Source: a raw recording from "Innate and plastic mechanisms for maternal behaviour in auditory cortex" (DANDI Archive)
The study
The authors image calcium in excitatory or inhibitory neurons of the auditory cortex of female mice while playing pure tones, recorded pup distress calls and calls morphed to be faster or slower. They ask how much of the cortex's sensitivity to pup calls is innate, and how experience with pups and oxytocin shape it.

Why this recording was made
It belongs to a control series in which virgin females never co-housed with pups heard calls under the microscope on three consecutive days. This is mouse NV103 (C57BL/6), day 2, imaged in vivo. Pup calls with changed intervals between syllables were played; the file label names call j5b, listed as a prototype, and a number series that may code the morphs (unsure). Sound times are not stored. One grey panel shows two-photon imaging of a calcium indicator (type not recorded) in excitatory neurons; a cell brightens as calcium rises with firing. The clip is an excerpt (raw frames 426-659 of 2020), 0 to 58.11 s, about 0.26 s per frame. A 7-frame (1.8 s) running mean and smoothing blur brief events; flickering grain is photon noise. Contrast is fixed; motion and bleaching are uncorrected. Scale is not recorded; the view may be rotated or mirrored. The excerpt was not chosen for its content and may be uneventful.

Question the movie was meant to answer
Do excitatory neurons in a pup-naive female change their calcium signal while tempo-morphed pup calls are played, and if so, which cells and when?

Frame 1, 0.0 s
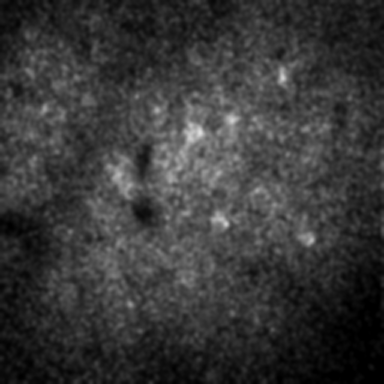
Excitatory neurons of the auditory cortex sit here in a dense felt of their own dendrites and axons, all filled with a calcium indicator. When such a neuron spikes, voltage-gated channels admit calcium, the indicator brightens, and pumps and buffers then clear the calcium over roughly a second, so brightness is a slow trace of firing. In other work on this cortical region, sound-evoked firing in superficial layers is sparse, restrained by local inhibition, and pup-call responses in naive virgins are weaker and more narrowly tuned to typical call timing than in mothers. The test is whether this female's neurons respond as syllable intervals are altered.

At the start most cells appear to be at low calcium, their bodies barely standing out from the diffuse neuropil glow. A few appear as faint rings, as expected if the indicator is kept out of the nucleus. About five compact somata or parts of somata are brighter, two of them neighbours near the centre. They may be firing, or may simply carry more indicator or a high resting calcium; one frame cannot separate these. The unlabelled dark gaps left of centre are probably blood vessels, useful landmarks for tissue movement.

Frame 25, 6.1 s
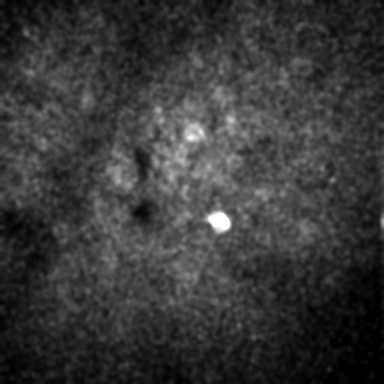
One excitatory neuron below the centre has just fired, probably in a burst. Its soma was dim and fading slightly through 5.1 s, then by 6.1 s brightens past the top of the display range, while the surrounding neuropil stays flat. The vessels hold their positions, so tissue movement is an unlikely cause. Spikes closer together than calcium clearance would stack their calcium entry into one large rise; the running mean hides the exact onset. Such firing in very few cells fits sparse cortical coding, but without sound times it could be call-evoked or spontaneous.

Two cells that began bright, in the upper right and lower right, sank into the background over about 2-3 s, consistent with calcium clearing after earlier firing, though slight focus drift could contribute. The central ring-shaped cell stays steadily bright, so it more likely has high resting calcium or more indicator than a transient. A sliver at the right edge brightens within the same half second as the active neuron. It may be a second neuron sharing the drive, but too little of it is visible to be sure.

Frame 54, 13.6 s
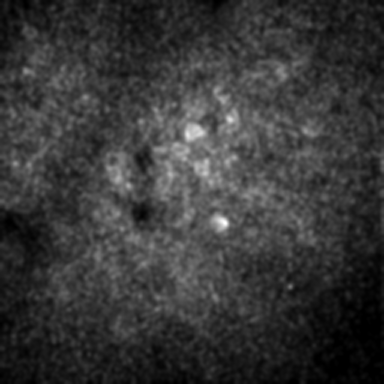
The neuron that fired is now clearing its calcium, slowly. The saturated area of its soma roughly halves near 7.4 s, holds to about 9.2 s and shrinks again, and a small core stays past the display range until about 12.5 s; by 13.6 s the cell is only moderately bright. That is longer than the roughly one-second clearance I gave earlier. The fall comes in steps, which suggests further spikes during the decay, although a large calcium load or a slow indicator could also prolong it and the clipped peak hides the amounts. As the glare falls, a short stub at its upper left becomes distinct, probably a proximal dendrite sharing the calcium rise; it is lost by 13.6 s.

No other soma gives a comparable transient. In the lower left, though, a compact spot much narrower than a soma brightens from 9.0 to about 10.6 s with faint strands above it. It may be part of another active neuron, or one passing through focus. At 13.6 s several central cells and fine strands in the upper right stand out together, probably through a small shift in depth. The sliver at the right edge has faded.

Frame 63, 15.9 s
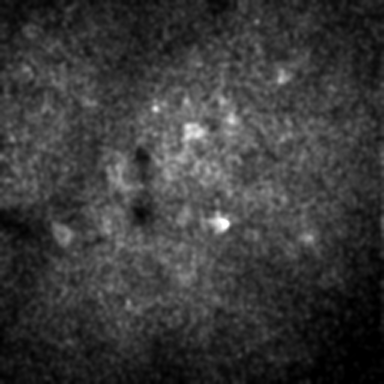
A second excitatory neuron, at the left beside a dark gap, probably begins to fire. Its soma is barely detectable at 15.1 s, then by 15.9 s stands out as a ring, as expected from cytoplasmic indicator around an unlabelled nucleus. This rise comes after most of the field has settled, and the tissue around it brightens little, so calcium entry is more likely than movement, though its peak has yet to be seen.

The first neuron also brightens again, from 13.8 s to about 15 s, and its stub reappears. Renewed spiking could do this, but cells in the upper right and lower right return over the same period while central cells blur and the upper vessel gap changes shape. Tissue moving back in depth probably explains part of the recovery. That weakens my earlier readings: those two cells' initial fading may have been largely focus drift, and the first neuron's decay time is uncertain. Without sound times, neither neuron can be tied to a call.

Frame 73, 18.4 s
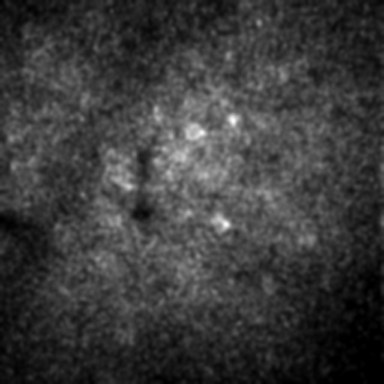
The left neuron has probably fired briefly and cleared its calcium. Its ring strengthens from 15.6 s, holds from about 16.4 to 17.2 s and is gone by 18.4 s. With the running mean allowed for, this fits a rise of about half a second and a fall of about one second, quicker on than off, as calcium entry followed by pumping and buffering would give.

Two other structures brighten with it. A small, compact one near the upper central cells, much narrower than a soma, is faint at 15.9 s, very bright from 16.4 to 17.7 s, then nearly gone by 18.4 s; it could be a dendrite in cross-section or the tip of a cell body. The ring-shaped neuron gains modestly from 15.9 to 17.4 s and falls back. Their plateaus last about as long as the running mean, so each true event was probably under a second.

Near-coincident rises could reflect a shared drive or a momentary depth shift. The upper-right and lower-right cells fade over the same period, so some change of depth is likely and the left neuron's firing is probable, not certain. The first neuron's dimming likewise mixes possible calcium clearance with movement.

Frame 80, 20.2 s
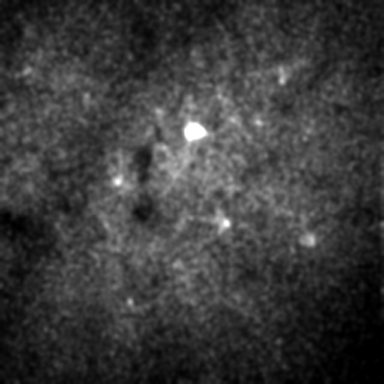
The ring-shaped excitatory neuron near the upper centre has probably just fired a burst. Its soma is moderately bright and still ring-like at 18.9 s, passes the top of the display range by 19.5 s and stays there through 20.2 s. Saturation and smoothing hide its nucleus, its peak and the exact onset. This fits the earlier idea that its steady glow was baseline, since calcium can still rise well above it. A faint strand running down and left from below the soma may be one of its dendrites, but the connection is unclear.

A second structure is active at nearly the same time: a compact spot on the cell beside the upper vessel gap brightens sharply from 18.7 s and stays bright through 20.2 s. It may be a small soma tip or a process with raised calcium.

Focus moves again over the same period: the upper-right and lower-right cells return, the bright cell to the ring-shaped neuron's right fades, and the first neuron shows a thin process reaching left. Movement may add to both flares, but the earlier return of those cells near 15 s brought nothing comparable in either place, so calcium entry is likelier. Any link to a call remains untestable.

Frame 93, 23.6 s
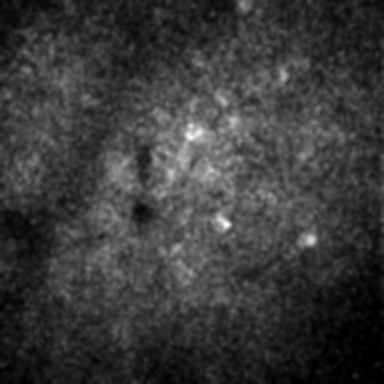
The ring-shaped neuron is now clearing its calcium after the probable burst. Its soma stays beyond the display range through 20.7 s, a darker centre reappears at 21.2 s and forms a clear ring by 22.0 s, and by 23.6 s only moderate, patchy brightness remains. The returning centre fits a nucleus that excludes the indicator and had been hidden by glare. The lower-right cell holds or gains brightness meanwhile, so pumps and buffers removing calcium explain this fall better than the shared fading seen earlier. The spot beside the vessel gap also fades gradually, by about 22 s. The strand below the soma now appears to join it at 20.7-22.5 s, strengthening the dendrite reading.

Other structures brighten in turn. The compact lower-left spot seen near 10 s returns at the same place, strong from 20.2 to about 21.7 s and gone by 22.5 s. A return so sudden and so brief fits a second calcium rise in one neuron, though refocusing is not excluded. A partly visible soma at the top edge rises from 21.5 s to a peak near 23 s, probably a further active neuron, but the edge hides most of it. The first neuron broadens as its thin process fades, probably through a small depth shift.

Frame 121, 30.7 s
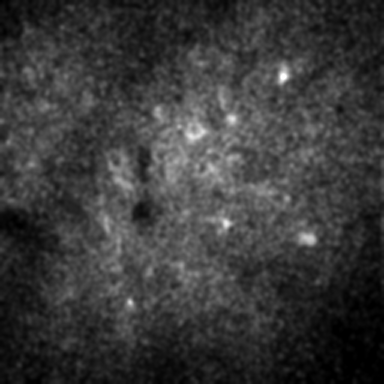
The excitatory neurons show no large somatic flare for about seven seconds. The top-edge soma dims gradually and reaches the background by about 26 s. Its rise took about 1.5 s and its fall closer to 3 s, which fits calcium clearance. The ring-shaped neuron has finished its fast clearance: its soma remains a modest ring around a dark nucleus from 24.8 to 30.7 s, much like its glow before the flare. That supports the steady signal being baseline calcium or indicator level, with the flare a discrete calcium rise on top.

The upper-right cell brightens unevenly from about 26 s and is strongest at 30.7 s. Modest firing could do this, but depth movement probably contributes: the lower-right cell fades by 25.9 s and recovers, and the first neuron's thin leftward process returns. The left neuron shows no convincing return while these cells come back, which favours firing over focus for its rise near 16 s.

The compact lower-left spot brightens for a third time, from about 29.7 s, and a thin process above it brightens as well, probably a dendrite of the same neuron. The return to the same spot about ten seconds after the last event makes repeated firing likelier than chance refocusing.

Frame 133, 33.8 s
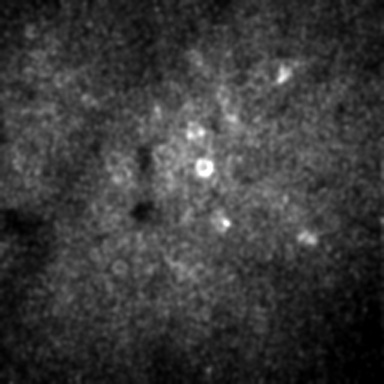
Another excitatory neuron, just below the ring-shaped one, has probably begun to fire. Its soma is barely separable from the neuropil through 32.8 s, appears faintly at 33.3 s and is a very bright ring by 33.8 s. The dark centre fits a nucleus that excludes indicator, so the cytoplasm carries the calcium rise. The running mean stretches the onset, and the peak may still be ahead.

Depth shifts again just beforehand: the first neuron loses its leftward process by about 32.3 s and its soma broadens, while a faint ring, probably a quiet cell, emerges in the lower left. That cell stays dim and the upper ring-shaped neuron changes little, so entering the plane alone poorly explains so strong a signal; spiking is likelier. Activity at any moment is still limited to very few cells, with no known sound to link them to.

The lower-left spot peaks near 31.0 s and is gone by 32.3 s. Its earlier events were equally short, so calcium clearing after brief firing explains this at least as well as loss of focus.

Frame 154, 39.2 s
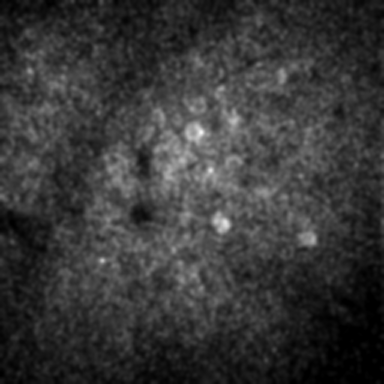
The neuron below the ring-shaped cell has now completed a short calcium transient. Its soma fills past the display range by 34.8 s, falls to a patchy partial ring by 35.6 s, is weak at 36.4 s and reaches the neuropil level by about 38.4 s. The bright plateau lasts about as long as the running mean, so the large rise itself was probably about a second or less, followed by a weak tail as pumps and buffers finished clearing calcium. The ring-shaped cell keeps its signal through the steep fall and the upper-right cell nearly does, so clearance explains it better than lost focus. Such a short transient suggests a brief burst. It also argues against a slow indicator as the cause of the first neuron's long decay; more spikes or a larger calcium load there is likelier.

No second burst follows, so firing stays sparse. From about 36.5 s the upper-right cell fades, and later the first neuron fills out and faint rings, probably quiet neurons, emerge above the ring-shaped cell and to the right of the neuron that fired. These mixed changes suggest a depth shift rather than shared activity.

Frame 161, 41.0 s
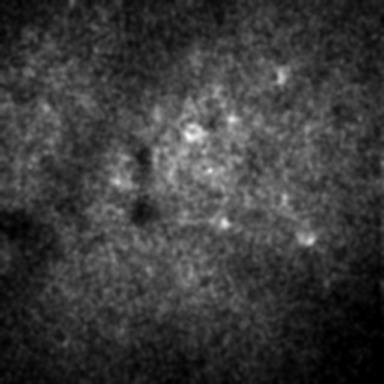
The excitatory neurons show no new large burst here; the tissue has probably moved back to a depth seen before. The first neuron shrinks from a filled soma at 39.2 s to a compact spot by 40.4 s, and its thin leftward process reappears. Meanwhile the upper-right cell brightens and the faint rings above and to the right fade. A similar combination appeared near 30.7 s, so a recurring shift in depth explains these opposite changes better than calcium clearing in some neurons while others fire. Its cause, perhaps body movement, cannot be seen.

The ring-shaped neuron stays bright around a dark nucleus throughout, so it probably spans both depths and is the better witness: its calcium shows no second flare. A tiny spot below it, already faintly present at 39.2 s, brightens at 40.4-40.7 s and weakens by 41.0 s, too small and brief to separate a local calcium rise in a process from movement. The compact spot on the cell beside the upper vessel gap, which flashed near 19-20 s, also brightens from 40.4 s, less strongly than before. It may be a small second calcium rise, but it comes with the shift. The left neuron stays at the neuropil level.

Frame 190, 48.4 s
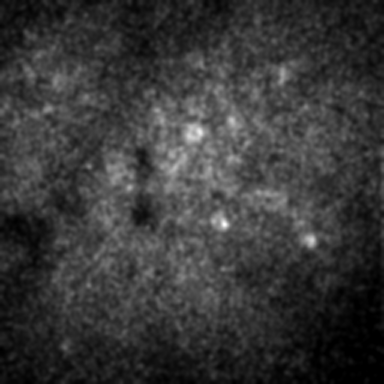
The excitatory neuron just below the ring-shaped cell has probably fired a second burst, about ten seconds after its first. Its soma is a faint ring at 42.2 s, very bright around a dark nucleus by 43.5 s, and beyond the display range at 44.5 s. It is a faint ring again by 45.8 s and lost in the neuropil by 47.1 s. This nearly repeats its earlier transient, suggesting another short burst and quick calcium clearance. The ring-shaped cell brightens only modestly, from about 42.8 s, and is already fading by 44.5 s, so movement alone poorly explains its neighbour's far larger rise. Repeated firing makes this cell a better candidate for sound responses, but two events without sound times cannot exclude spontaneous firing. The tiny spot near 41 s lies where this soma sits, so it was probably part of the cell rather than a separate process.

The upper-right cell also brightens to 44.5 s and fades by 47.1-48.4 s. Modest firing is possible, but the first neuron fills out as it fades, so another depth shift probably contributes.

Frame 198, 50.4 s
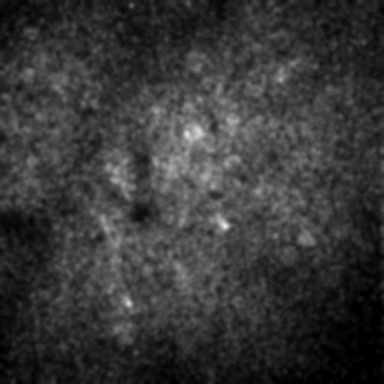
The lower-left neuron has probably fired again. Its compact spot returns at the same place as near 10, 21 and 31 s, rising abruptly at about 49 s and still bright at 50.4 s. A thin process, probably one of its dendrites, emerges below and left of the vessel gaps from 49.4 s and runs down toward the spot, just above a faint rounded patch that may be the soma. Spot and process brightening together, as they did near 31 s, fit calcium entering one cell. The tissue's sideways position differs between these events, which makes one repeated focal plane a weaker explanation, though depth still cannot be excluded.

The imaged plane also seems to move. The first neuron's rounded soma shrinks from 48.6 s to a compact spot with a short stub at its upper left, while the lower-right cell falls from a bright spot to a dim, broader, wedge-shaped profile. Calcium clearance alone would dim a cell without reshaping it, so these are more likely new sections through the same neurons. Faint rounded bodies, probably quiet somata, also appear at the top centre and beside the lower-right cell. The ring-shaped neuron stays at its modest baseline, giving no sign of a shared response.

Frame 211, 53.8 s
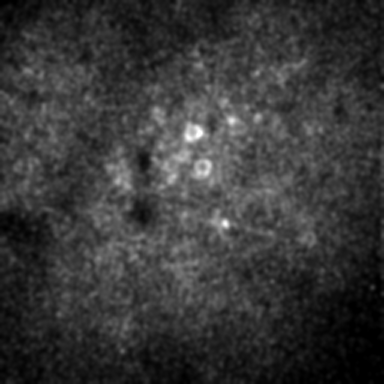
The excitatory neuron just below the ring-shaped cell has probably begun a third burst. Its soma cannot be separated from the neuropil through 53.2 s, then by 53.8 s is a bright, complete ring around a dark nucleus, matching the start of its two earlier transients. The ring-shaped cell and first neuron barely change over that last step, so calcium entry is likelier than movement, though the peak has yet to be seen. The three onsets lie roughly ten seconds apart. A regularly repeated sound could drive that, but so could a slow internal rhythm or chance, and without sound times three events cannot decide.

The lower-left spot and its dendrite fade together by about 51.5 s, again after little more than a second, as calcium clearance after brief firing would give. Depth probably shifts as well: the ring-shaped cell sharpens and brightens gradually from 52.2 s, the lower-right cell becomes a faint ring, and thin processes, probably dendrites or axons, emerge by 53.2 s. The ring-shaped cell's gain is therefore weak evidence of firing.

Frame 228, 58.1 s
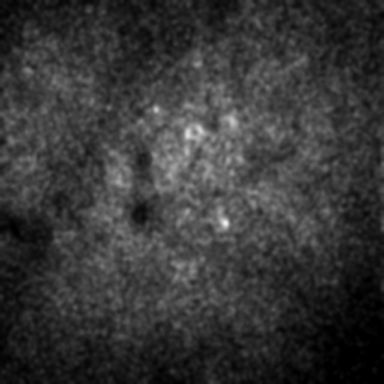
The excitatory neuron just below the ring-shaped cell completes a third, smaller calcium transient. Its soma is slightly brighter by 54.5 s and still a strong ring around its nucleus at 55.3 s, without filling past the display range as in the first two. By 55.8 s only faint, patchy signal is left, but it stays above the earlier quiet level until about 57.6 s and is lost by 58.1 s. The flat plateau lasts about as long as the running mean, as it did in the earlier transients, so the large rise was again brief; fewer spikes would make it smaller. The weak tail is what calcium clearance should leave. Some depth change is possible, since the thin processes and lower-right ring fade around then, but a complete ring in the same place at a third ten-second interval favours firing.

The ring-shaped cell settles to its modest baseline by 56.6 s. The first neuron broadens and brightens near 55.3-56.3 s, then shrinks to a spot with its stub, probably through movement, though a small calcium rise is possible. Overall, a few neurons fired briefly, one of them probably three times at even spacing, with no link to a call shown.

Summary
Excitatory neurons of the auditory cortex admit calcium through voltage-gated channels when they spike, then pumps and buffers clear it, so the indicator gives a slow trace of firing. Over this minute most cells stayed near the neuropil level, and about five probably fired. A neuron below the centre flared by 6.1 s, stayed partly saturated until about 12.5 s and dimmed by 13.6 s. The left neuron rose briefly at about 16-17.4 s. The upper central ring-shaped neuron flared at 19.5-20.7 s and was a modest ring again by 23.6-24.8 s. The neuron just below it flared at 33.8-34.8 s and 43.5-44.5 s, and more weakly at 53.8-55.3 s, each time with a bright phase of a second or so and a weak tail. A compact spot in the lower left brightened near 10, 21, 31 and 50 s, clearly joined by a thin process near 31 and 50 s, probably one neuron firing repeatedly. Smaller rises at the right edge (6 s), the top edge (22-26 s) and beside the vessel gap (19-21 s) are possible further events, so activity was sparse but not strictly one cell at a time. Slow depth shifts probably explain much of the coming and going of the upper-right and lower-right cells.

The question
The movie answers this partly. Some excitatory neurons in this pup-naive female probably did change their calcium: the first neuron at about 6 s, the left neuron at about 16 s, the ring-shaped neuron at about 20 s, its lower neighbour at about 34, 44 and 54 s, and the lower-left neuron at about 10, 21, 31 and 50 s. Whether calls drove these events is not answered at all, because sound times are not stored and no morph can be matched to any rise. Without a silent or mother comparison, the sparseness says nothing specific about naivety; in awake rats, too, sounds strongly drive under 5% of auditory cortical neurons at any instant (PMC2214813). Movement and saturation also prevent reliable counts or amplitudes.

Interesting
1. The neuron below the ring-shaped cell rose three times about ten seconds apart, and the lower-left spot returned at gaps of about 11, 10 and 19 s, at different moments from it. This could be a response to a repeated sound, a slow rhythm or chance. I am fairly confident of the rises, much less of a shared cause. Aligning the full recording to sound times and comparing silent periods would test it.

2. The first neuron's calcium stayed high for several seconds and fell in steps, while its neighbours' large rises lasted a second or a few. It may have kept firing or may buffer calcium differently; confidence is low, since the peak is clipped and depth shifted. Motion-corrected, unsaturated imaging with a targeted patch recording would decide.

3. Near 16-17 s the left neuron, a compact structure near the upper central cells and, more weakly, the ring-shaped neuron brightened within about half a second of one another. A shared input or a momentary depth shift could do this, and I cannot choose between them. Body movement may shift the tissue and also alter cortical activity; a body camera and a calcium-insensitive second label would separate the two.

